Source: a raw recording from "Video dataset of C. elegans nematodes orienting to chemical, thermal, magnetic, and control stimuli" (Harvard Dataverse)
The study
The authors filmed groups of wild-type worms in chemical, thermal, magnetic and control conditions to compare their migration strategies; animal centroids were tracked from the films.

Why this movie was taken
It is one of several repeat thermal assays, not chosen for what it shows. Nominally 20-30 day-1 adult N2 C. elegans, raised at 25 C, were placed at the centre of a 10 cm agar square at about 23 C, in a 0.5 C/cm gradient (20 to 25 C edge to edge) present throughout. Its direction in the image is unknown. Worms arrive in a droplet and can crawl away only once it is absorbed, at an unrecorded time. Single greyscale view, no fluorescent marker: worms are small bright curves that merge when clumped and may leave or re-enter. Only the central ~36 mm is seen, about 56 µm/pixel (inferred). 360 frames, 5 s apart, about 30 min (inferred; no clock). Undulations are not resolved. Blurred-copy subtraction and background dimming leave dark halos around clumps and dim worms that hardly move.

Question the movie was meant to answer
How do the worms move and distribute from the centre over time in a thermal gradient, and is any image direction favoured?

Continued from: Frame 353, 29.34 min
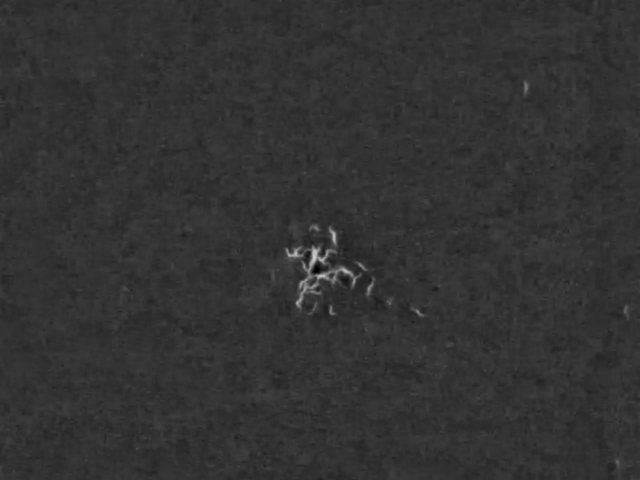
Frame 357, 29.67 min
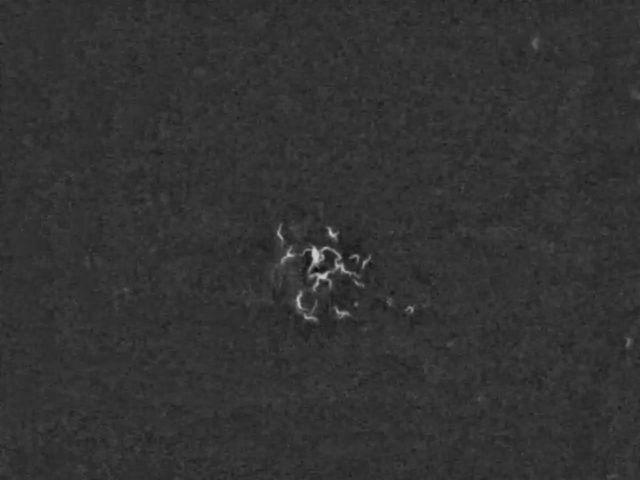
The clump is fragmenting on several sides at once, as release now outpaces recapture. By 29.50 min the bodies beside the faint worm below have parted from the core, leaving bare agar between. On the flank away from the free animals, the projecting tangle resolves into two worms; one gets clear, while the other still nearly touches the core. On the flank facing the free animals, two worms also lie clear by 29.67 min. Thinner liquid and less entanglement probably let worms pull free, but one of the separated top pair merges back by about 29.42 min. The other extends outward, then curls and becomes compact, probably reorienting.

Below the clump, a flank escapee runs about 1.5 mm and meets another worm by 29.59 min; whether they will part is unclear.

The upper outlying worm runs about 2.5 mm upward, slowing, while the edge worm runs 2 mm down, then backs up slightly. The lowest outlying worm reaches the lower field edge, where only part of it still shows, and the nearest free worm coils. Releases in many directions and opposing runs still show no common thermal heading.

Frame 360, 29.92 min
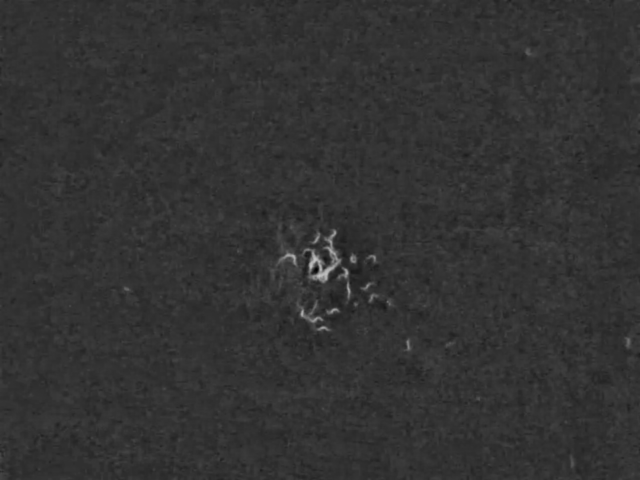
The clump keeps shedding worms, but some freed ones turn back, so dispersal is still incomplete at the end of the film. On the flank facing the free animals about four worms now lie clear of the core, one of them coiled. Below it, the two worms whose parting was unclear separate by 29.75 min, again showing that contact alone need not hold them; nearby bodies also draw apart, leaving one worm clear, and two more linked bodies barely touch the core. However, the escapee on the far flank curls, returns and probably overlaps its neighbour, while a body from the core reaches the curled worm on top, probably rejoining it. Recapture therefore persists.

The nearest free worm uncoils and runs downward at up to about 0.2 mm/s, consistent with an omega turn ending in a new run. The upper outlying worm ends its upward run and turns back, and the edge worm pauses. The worm at the lower field edge probably crawls back into view, and a faint body shows at the outer edge, perhaps a worm entering. Late release and constant turning leave any thermal preference unresolved.

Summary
Each worm crawls by body-wall muscle bending, combining runs, pauses and sharp turns; AFD-based temperature sensing, known from other work, could bias these. Here release from the central aggregate limited dispersal more than navigation did. At 0 min about eight worms lay separate around two clumps. Free worms ran at about 0.1-0.2 mm/s, but by 5.4 min several had been recaptured or had probably left the field, two on opposite sides. The clumps exchanged bodies, merged by about 11 min and stayed compact at 13.6 min. Bodies reached out repeatedly from 14 min and some worms got 2-4 mm away, but most came back. Two lasting escapes came clear at about 20-22 min. From 28.0 to 29.9 min the core opened into loops and shed worms on several sides, though some rejoined. Adhesion by residual liquid and entanglement, gradually overcome by crawling force, probably explains this. The liquid itself was never visible, and other causes of clumping remain possible. Two no-stimulus control films also kept a central clump and spread mostly after 15-20 min, so late release does not require a thermal gradient.

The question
Partly answered. The worms spread late and unevenly: most remained in or near the centre, and a few explored more than 10 mm away through runs broken by turns. Early departures went to opposite sides (4.17 and 5.42 min). From about 8 min, every worm seen more than 5 mm from the centre was on the right side of the image (14.83, 28.00 min), and many worms freed at the end lay right of or below the core (29.92 min). That could be a weak bias, but it rests on two to five non-independent animals, their headings kept diverging, release may have been one-sided, and the controls also had one-sided spells when few worms were out. With the gradient's direction unknown, thermal preference is unresolved.

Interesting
1. The aggregate loosened and re-formed for about 28 min, then broke up within two: its largest connected mass held about 80% of the central worm area until 29.5 min and under half in the last 30 s. In one control the same opening was gradual, over roughly 10-22 min. Release may be self-reinforcing, since fewer overlapping bodies share less liquid. The late opening is clear, the mechanism a guess. Vary droplet volume and worm number while imaging the liquid, and compare *npr-1* mutants to test social aggregation.

2. Worms that touched or nearly touched away from the core often parted (17-18, 20.2, 22.3, 29.75 min), whereas those touching it were often absorbed. Holding may need liquid or many bodies rather than contact alone. I am moderately confident, as identities are lost in clumps. Stage single encounters on dry and wet agar.

3. One worm flexed within about 1 mm until roughly 7.3 min, then ran; another also flexed locally before running later. This may be the local-to-global search change known after removal from food, which random variation in turning can also produce (PMC12310198), or recovery from handling. Confidence is low with two animals. Track identified worms at higher resolution, with varied time off food and isothermal controls.

4. A freed worm paused at 23.9-24.6 min, left a lasting bright spot, and paused there again at 26-27.3 min. Eggs are one guess, a mark in the agar another. Image such spots at higher magnification.

